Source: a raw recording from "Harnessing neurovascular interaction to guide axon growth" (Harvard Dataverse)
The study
The authors grow microvessels from human brain endothelial cells (hCMEC/D3, unlabelled) and GFP-labelled human brain pericytes in a collagen/hyaluronan hydrogel inside a microfluidic device, for use in spinal cord repair. In a separate barrier assay, 4-kDa FITC-dextran is perfused through the gel, outside the vessels, with or without thrombin, a barrier-disrupting control. No neurons are described in this assay.

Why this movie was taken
It is one of many stage positions recorded for that assay; fields from one device may overlap, and not every field need contain a lumen. The file name indicates culture without flow and perfusion at 1 µL/min, and names no thrombin; the paper gives day 5. Cells and dye are inferred from the paper. One live confocal plane; grey is 488 nm fluorescence, combining GFP (bright cells) and dextran (diffuse). Dye-excluding cells or lumens would look dark. 61 frames, 59.9 s apart, 0 to 59.9 min from frame 1; perfusion onset is unrecorded. 0.82 µm/pixel, fixed contrast, gamma 0.7, smoothed, not registered, so drift or focus change can move cells. The abrupt view change at frame 57 is an imaging artefact (inferred sample or focus shift).

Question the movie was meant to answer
How is dextran fluorescence distributed in the gel and in any vessel lumens over time, without thrombin?

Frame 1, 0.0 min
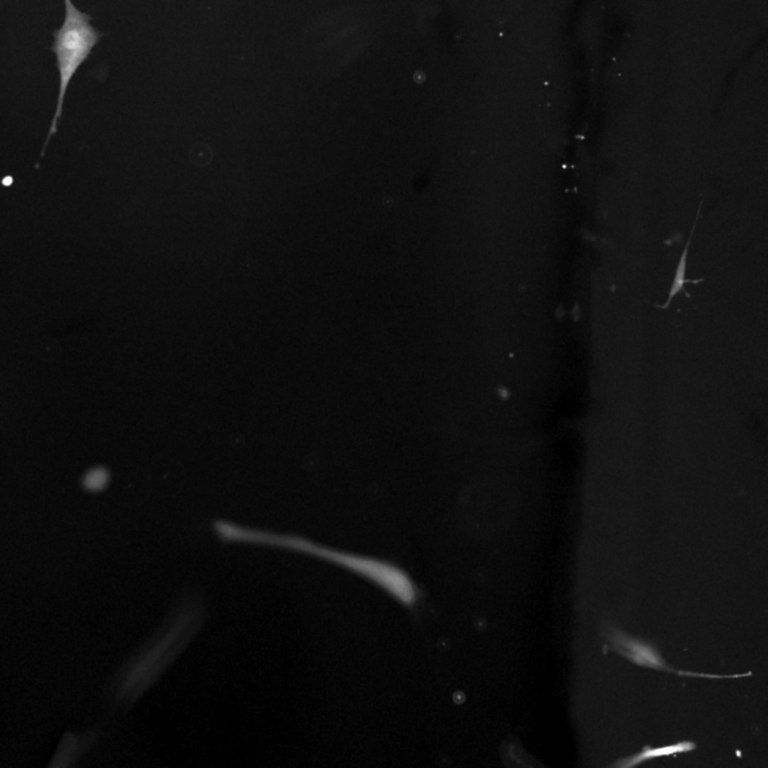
The system is a model of the brain microvessel wall in a soft collagen/hyaluronan gel. Endothelial cells can join into tubes sealed by junctions, while pericytes normally lie along them, reach out long processes and help stabilise the barrier. The assay supplies 4-kDa dextran outside the vessels. So small a tracer should pass readily through gel pores. It diffuses at about 135 µm²/s in solution and is slowed only slightly by plain collagen gel, though more where cells have condensed the matrix [PMC3842966], so crossing 300–500 µm should take very roughly 5–15 min. A tight endothelium should slow its entry into a lumen; without thrombin, no junction opening is being provoked.

At this moment the pericytes are spread and apparently attached to matrix. Several are spindle-shaped with long, thin processes, and one small cell is branched; the blurred ones lie partly outside the focal plane. One compact, round GFP-positive body may be a rounded cell or a cell cut end-on.

Most of the gel is nearly dark, so little dextran has probably reached it. A faint, even haze fills the region beyond a long dark band, perhaps early dye, although background cannot be excluded. That band could be a dye-excluding endothelial structure or lumen, or a gel boundary or fold. Unlabelled endothelium cannot settle this, so no lumen is established yet.

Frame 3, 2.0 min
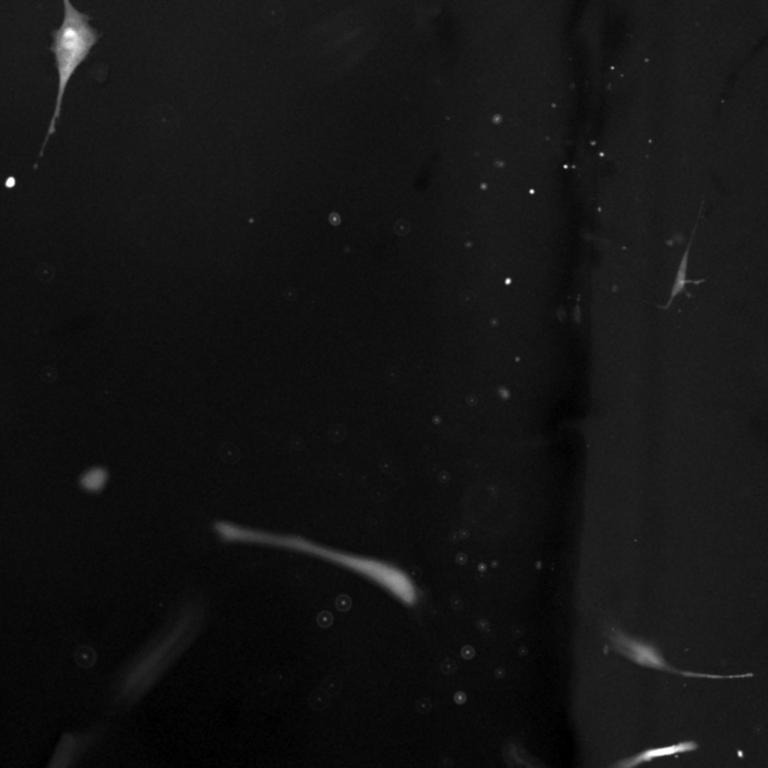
Small particles are reaching this plane faster than dye is visibly building up. Bright points multiply on both sides of the dark band and farther out. Several that appear by 1.0 min hold their place at 2.0 min, as if they had settled or been caught in the matrix, while others come and go and are probably still suspended in fluid. Their sudden arrival suggests delivery by flow or settling rather than cell migration. They could be dextran aggregates, debris or cell fragments; the shared fluorescence channel cannot tell which.

The diffuse signal rises slightly at most, so free dextran may be starting to enter. The band stays dark, but paired points side by side within it could be reflections from a wall-like surface, making a gel or device boundary more plausible than a sealed lumen, without proving it.

The pericytes keep their processes and spread shapes, with no visible retraction. Two minutes is short for pericyte remodelling, so this shows only that they have not acutely contracted.

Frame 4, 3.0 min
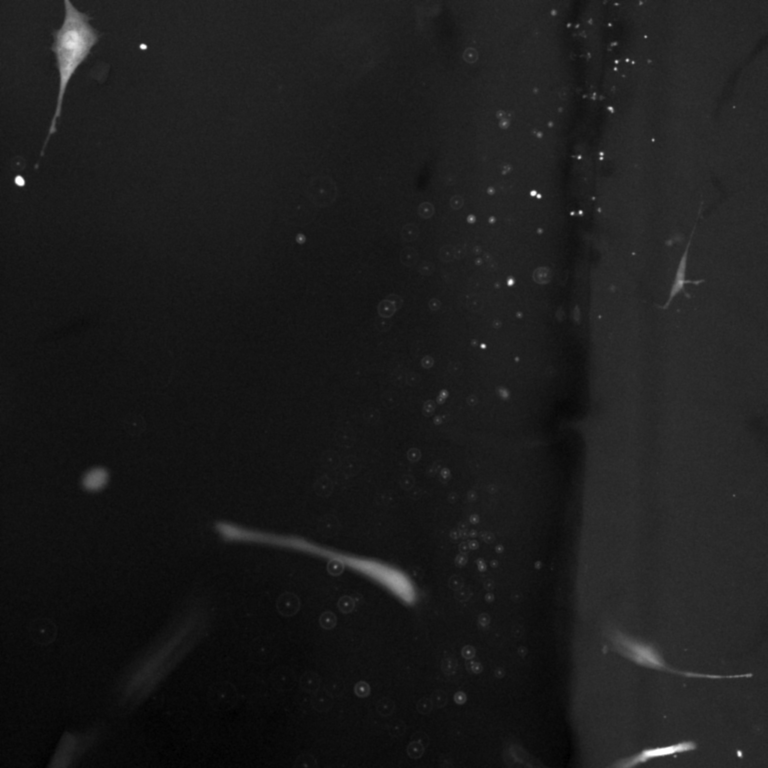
Dissolved dextran is now probably entering this plane on both sides of the dark band at once, and unevenly. The even haze beyond the band, around the branched pericyte and the long-tailed one, nearly doubles within a minute. On the near side the rise is about two-thirds as large right beside the band, half as large around the tailed pericyte and only about a quarter as large near the club-shaped pericyte. The pericytes stay equally bright and sharp, so a change in focus or illumination is unlikely. Such a simultaneous rise, with no visible front, suggests that dye reaches these regions from above, below or a nearby fluid path, rather than by slow diffusion across the field.

The step at the band's edge sharpens, so the band may hinder dye or simply separate compartments. Without an endothelial marker, this is not evidence of a tight vessel wall.

Particles keep accumulating, especially in a loose cluster on the near side. Many of them are ringed, so they lie off the focal plane. They arrive in the same minute as the dye, which fits a pulse of perfused fluid reaching this field, but they are abundant where the haze is weakest, so particles and dissolved dye are distributed differently. The pericytes show no retraction.

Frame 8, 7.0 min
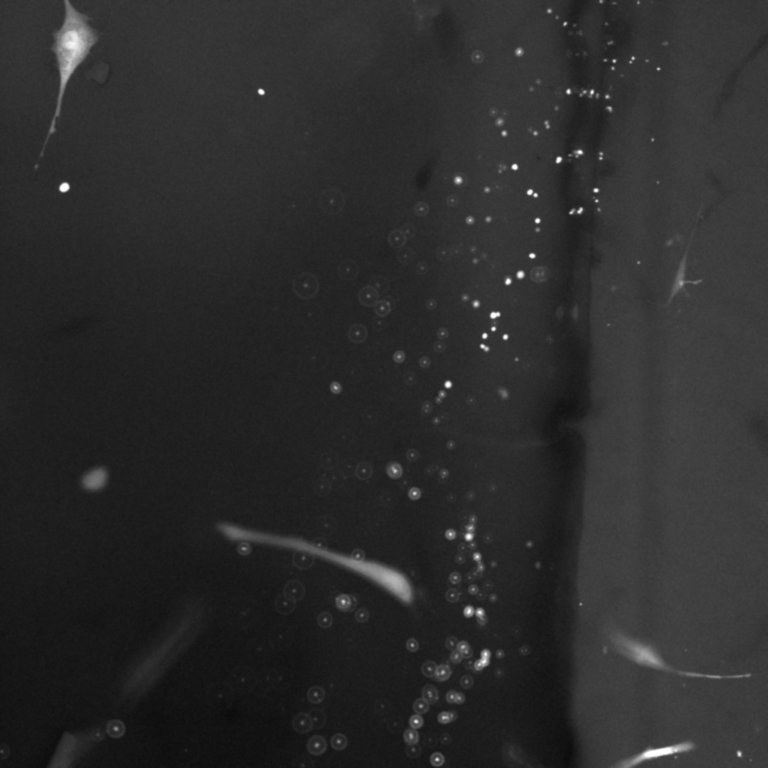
Dextran arrives in a burst that ends at about 5 min. Haze climbs quickly on both sides until 5.0 min and then slows three- to six-fold, as if a pulse of dye had reached the field and slower spreading through gel had taken over. The region beyond the band still leads. The near side brightens more around the large tailed pericyte and toward the upper band than below the club-shaped pericyte, probably because that gel is fed by a slower or longer path. Small dark patches and thin dark strands now stand out on both sides. They exclude dye and could be unlabelled endothelial cells, but gel defects are possible and none shows a clear lumen.

Two bright, compact bodies near the tailed pericyte travel steadily toward the band, at roughly 30 and 10 µm/min. That is too fast for ordinary pericyte migration through matrix, so slow flow probably carries them, though the pericytes beside them stay put. Other particles lodge and persist, and newcomers join them in clusters along the near side of the band, consistent with settling or capture at a surface.

The pericytes stay in place. The branched one dims along its body, upper process and curled lower end while its side process brightens slightly. Dye masking would not spare one branch, so the cell is probably shifting through the focal plane.

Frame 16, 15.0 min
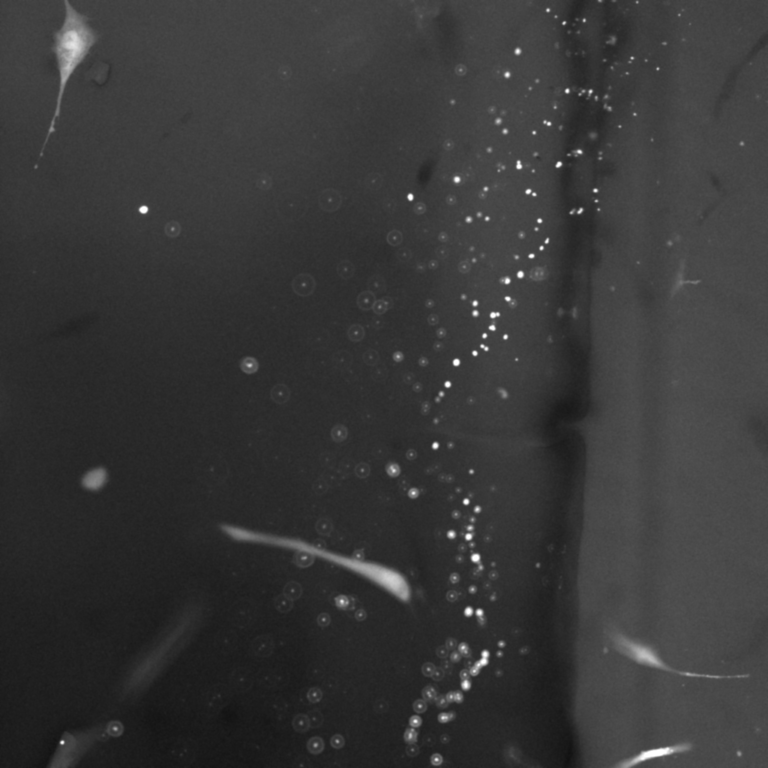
Dextran continues to fill both compartments, and the near side still receives it unevenly: the haze is stronger around the tailed pericyte and along the upper band than below the club-shaped pericyte. The band stays darker than either side, and still no dye-excluding lumen can be identified.

The particles now suggest an open fluid path. A faster body covers nearly 60 µm in a minute, then one probably the same lodges at the edge of the particle field. Another overtakes the slow body, which keeps creeping at about 10 µm/min. Cell-sized bodies should not pass freely through hydrogel pores, so they probably travel in a fluid layer, slower close to a surface. Settled ones lengthen a sharp chain, while those farther from the band are increasingly defocused, as expected on a sloping gel surface crossing this plane.

The pericytes remain anchored. The branched one loses its upper process and curled lower end and keeps less than a third of its starting contrast in the body, while its side process stays as bright as before. Its body also dims in absolute terms as the dye around it rises, so masking by dye cannot explain the fade. A slow move of the cell or focal plane in depth, leaving only the side process in focus, is the better reading, and cell loss need not be invoked.

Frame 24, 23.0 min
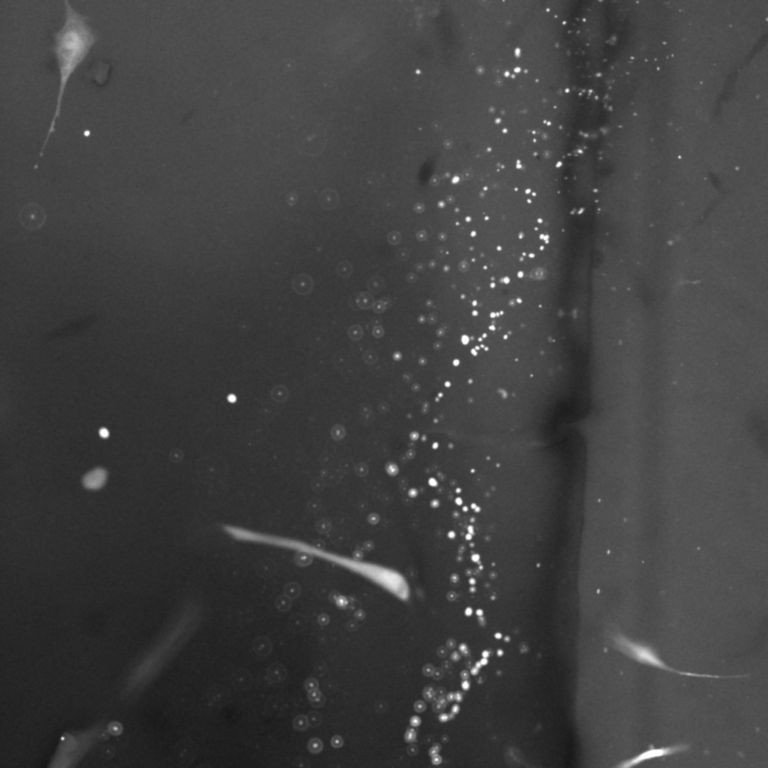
Dextran is now rising mainly on the near side. Its haze strengthens around the tailed pericyte and along the upper band, where by 23 min it already matches the compartment beyond the band, and then spreads toward the club-shaped pericyte. The compartment beyond the band gains less and may be nearing a plateau. A spindle-shaped dark patch sharpens in the rising dye, as expected of a single unlabelled cell excluding it. Neither it nor the oval patch nearer the band shows the walls of a lumen.

Transport toward the band continues, at speeds that change along the way. The slow body drifts about 13 µm/min until 20 min, then covers 30 µm in the next minute and is gone at 22 min. A larger newcomer does the reverse, moving about 50 µm in one minute and then about 7, while another goes from 30 to 50 µm/min. Single bodies that slow and speed up suggest intermittent contact with a surface under flow. The spread pericytes stay fixed beneath.

The branched cell loses its body and keeps only a weakening side process, while the long-tailed pericyte's cell body gains contrast. Rings around lodged particles are also tightening, so the plane is probably moving through the gel in depth; GFP loss or withdrawal is not needed to explain the fading.

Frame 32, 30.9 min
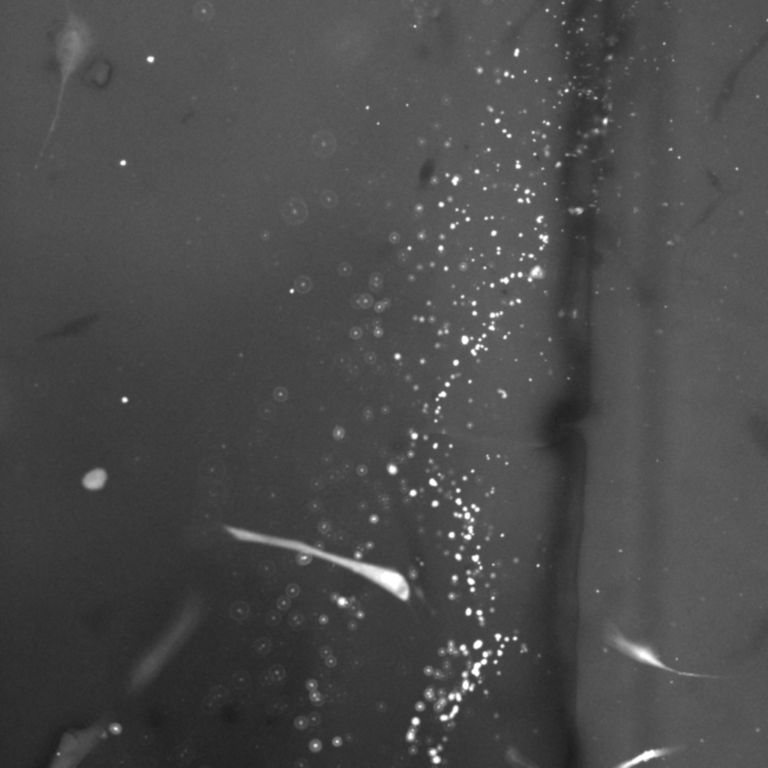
Dextran is still filling the near side. The haze around the tailed pericyte has nearly caught up with that beyond the band, which rises only a little, and the strip along the upper band now slightly exceeds it. The gel below the club-shaped pericyte still lags. As the dye rises, the dark spindle and a rimmed patch beside the tailed pericyte stand out more, as expected of unlabelled cells excluding it. Neither resolves into a lumen.

The tailed pericyte loses more than half of its contrast while keeping its outline and thin process, so it is losing signal rather than retracting. Brighter dye cannot explain this, because the cell itself darkens. The club-shaped pericyte, the compact body and the long-tailed pericyte all brighten and sharpen over the same minutes, and rings around lodged particles tighten. That argues against general bleaching or GFP leakage and favours a slow shift of the plane through the gel.

Slow flow over the fixed cells continues: one body travels about 13 µm/min from 24 to 28 min, another only about 4. The body beside the compact cell moves about 36 µm in the minute to 25 min and is gone by 26, probably carried out of plane.

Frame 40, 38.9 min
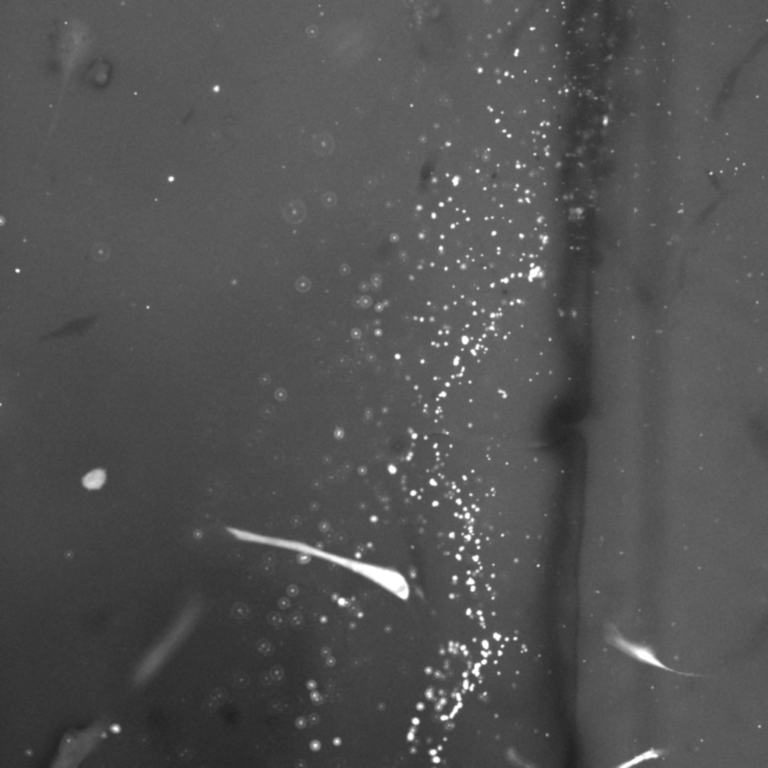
Dextran keeps filling the near side: its haze around the tailed pericyte now matches that beyond the band, where it has nearly levelled off, and the strip along the upper band is a little brighter than either. The gel below the club-shaped pericyte brightens but still lags, as expected at the end of a longer path. Rising dye further sharpens the dark spindle and a thin dark strand beside the club head, probably unlabelled cells, but still no lumen.

The tailed pericyte fades almost into the haze, with its process barely traceable, while the club-shaped cell and compact body keep brightening. Rings around lodged particles go on shrinking and many close to points, so the focal plane is still moving in depth through a tilted population of cells. Beyond the band, the long-tailed pericyte shows a shorter visible process as its body brightens, and the sharp part of a neighbouring slanted cell slides along it. Both look like different heights of fixed cells coming into focus, so neither tip withdrawal nor GFP loss is needed.

Flow continues unevenly: two bodies creep at roughly 5–9 µm/min, one of them almost stalling for a few minutes, while another covers about 40 µm/min, over particles that mostly stay lodged.

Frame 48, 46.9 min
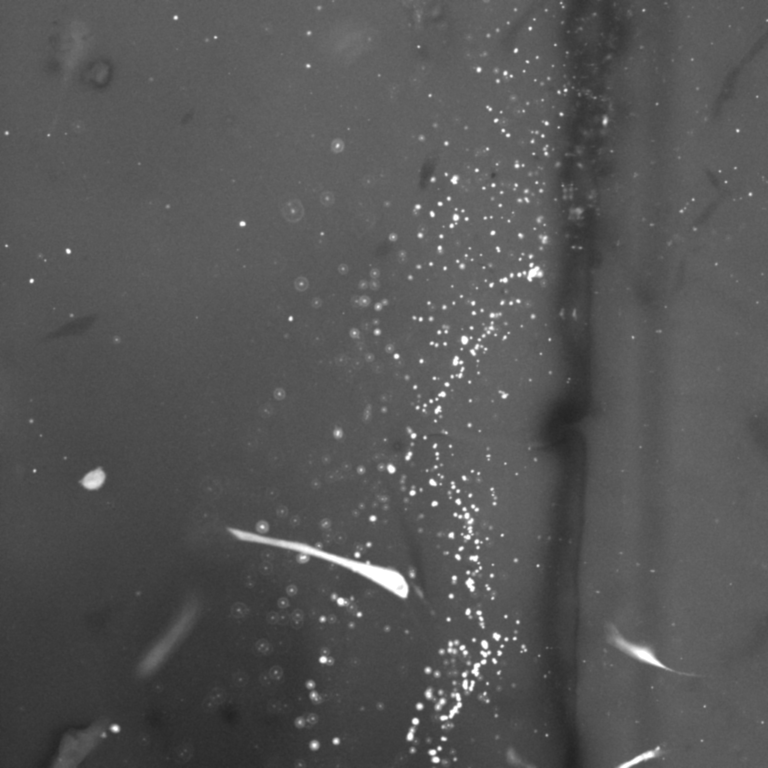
Dextran entry is slowing in this field. The haze around the tailed pericyte and along the upper band changes little, having reached or slightly passed the level beyond the band, while the gel below the club-shaped pericyte gains a little and still lags. There the dark strand beside the club head can be traced farther, as expected of a thin dye-excluding cell or gel seam, but it encloses no lumen.

The tailed pericyte is now only a patchy trace, with no clear process. Because the club-shaped pericyte and the compact body keep gaining brightness and sharp edges, it has most likely passed out of the focal plane; leakage of its GFP cannot be excluded for this one cell. The compact GFP-positive body, now in focus, shows small points at its rim that appear, vanish and reappear at different places from minute to minute, with two at 46.9 min. These are probably short protrusions or blebs of a live cell, although passing particles could mimic some.

Slow flow continues: one body moves about 9 µm/min throughout. Another moves about 10 µm/min at first and then speeds up, covering nearly 50 µm in the minute before 45.9 min as it nears the particle field. A particle lodges beside the club pericyte's thin tip by 41.9 min and stays.

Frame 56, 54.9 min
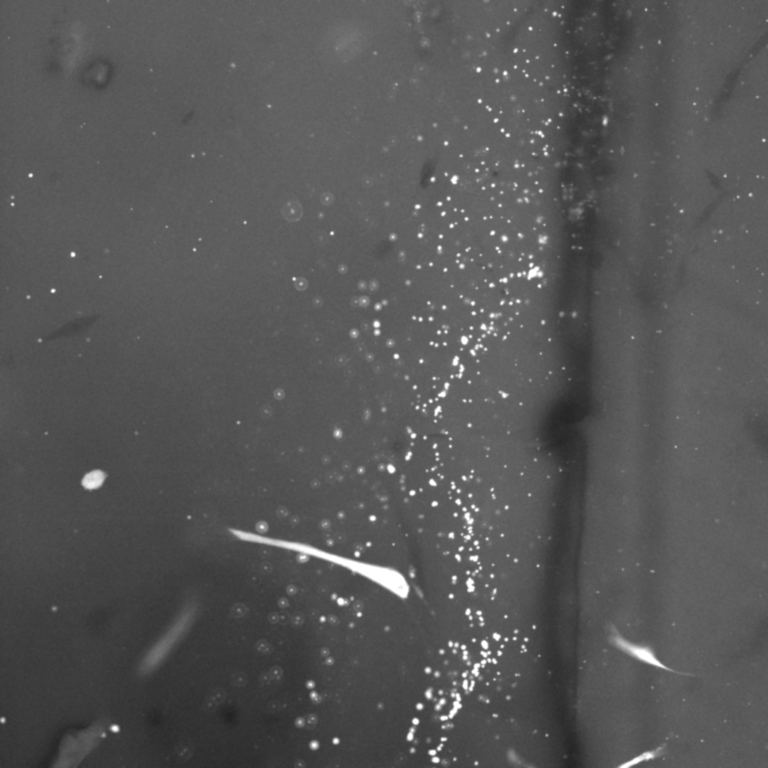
Dextran is close to a plateau over much of this field. Haze along the upper near side and beyond the band barely changes. Below the club-shaped pericyte the gel gains a little but stays at about half that level, so the difference is closing very slowly, if it will close at all in this plane. The dark spindle, rimmed patch and strand keep excluding dye. Their persistence suggests intact unlabelled cells, or dense matrix, rather than sealed lumens.

The pericytes are nearly static. The club-shaped cell keeps its bright head and long process, while the tailed cell remains a faint remnant. The compact body goes on losing and gaining tiny rim points: the two seen at 46.9 min are gone, and others show at different places at 48.9–54.9 min over a nearly constant outline. Turning of the whole cell would carry the points round together, so short-lived protrusions or blebs of a live cell fit better.

Slow flow persists: one body advances roughly 8 µm/min until 49.9 min, then speeds up to about 25 µm/min by 51.9 min as it nears the particle field. Most lodged particles hold, but a large ringed one above the field is gone by 47.9 min, so capture is sometimes reversible.

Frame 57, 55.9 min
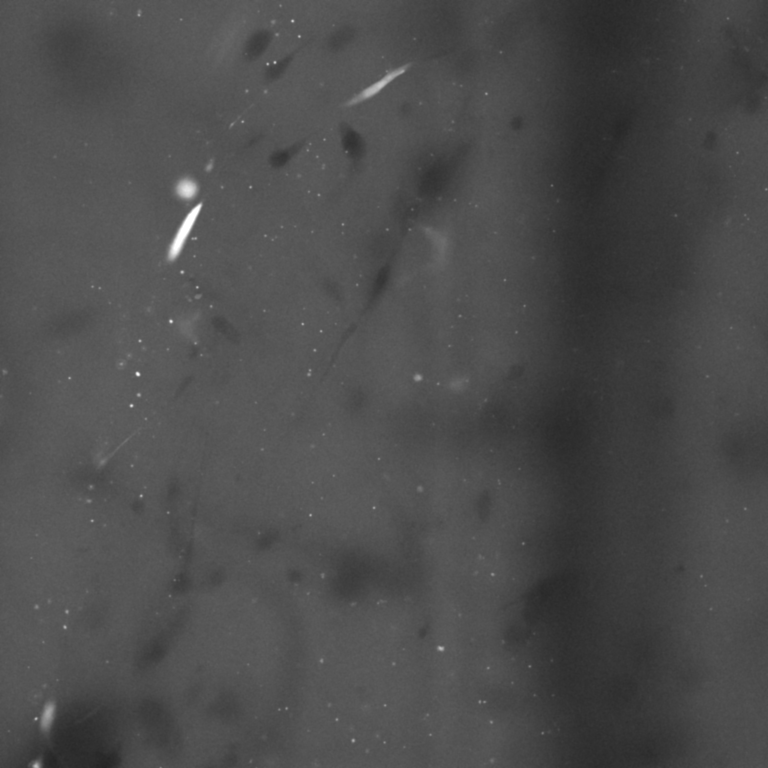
The sample or focus has probably shifted, so this view shows different cells and not a biological response. Pericytes cannot vanish, appear and reorient across the whole field within a minute. The club-shaped pericyte and the crowded particle field are gone, while a broader, blurred dark band keeps roughly its old place, which favours a change of depth over a purely sideways move.

Dextran is also abundant here, at a fairly even level on the near side, so dye has probably permeated more of the gel than the earlier plane showed. Its filling history is unknown, and the lag below the club-shaped pericyte can no longer be followed.

Many dark spindles, some with thin tails, exclude dye as intact unlabelled cells would. Several lie roughly end to end along an oblique line, perhaps an endothelial cord, but no walls enclose a lumen. A larger dark area at the field's edge, beside a GFP-positive cell, could be a lumen or a gel defect; it is too blurred and cropped to decide.

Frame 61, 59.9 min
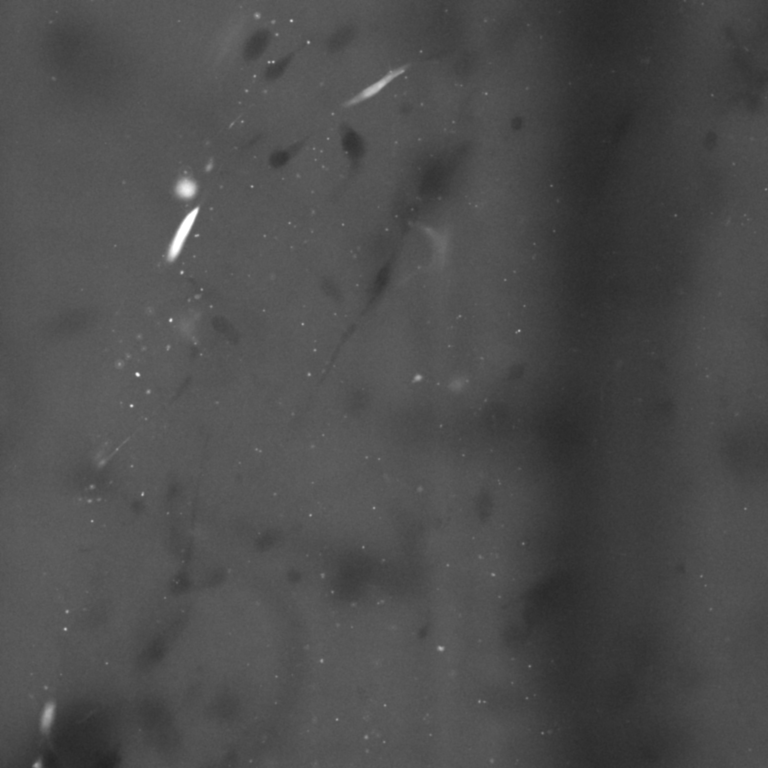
Dextran in this plane now looks near steady state. The haze on the near side neither rises nor falls visibly over four minutes, so supply and loss are roughly balanced, or any further change is too slow to see here.

The dark spindles and tailed cells keep excluding dye with sharp outlines, as expected if their membranes are intact. They are probably endothelial, although pericytes lacking GFP would look the same. The oblique cord and its thin tail persist without walls around a clear space. The large dark area beside the GFP-positive cell does not fill, but that cannot be read as barrier function while its walls and identity remain unresolved.

The pericytes hold position and shape. A curved, faint one beside the cord sharpens slightly, more likely from small settling in depth than from growth. Many particles stay lodged while others change from minute to minute, so some are still mobile, but no slow cell-sized traveller can be followed here. The field therefore shows dextran permeating the gel, without establishing a tight lumen.

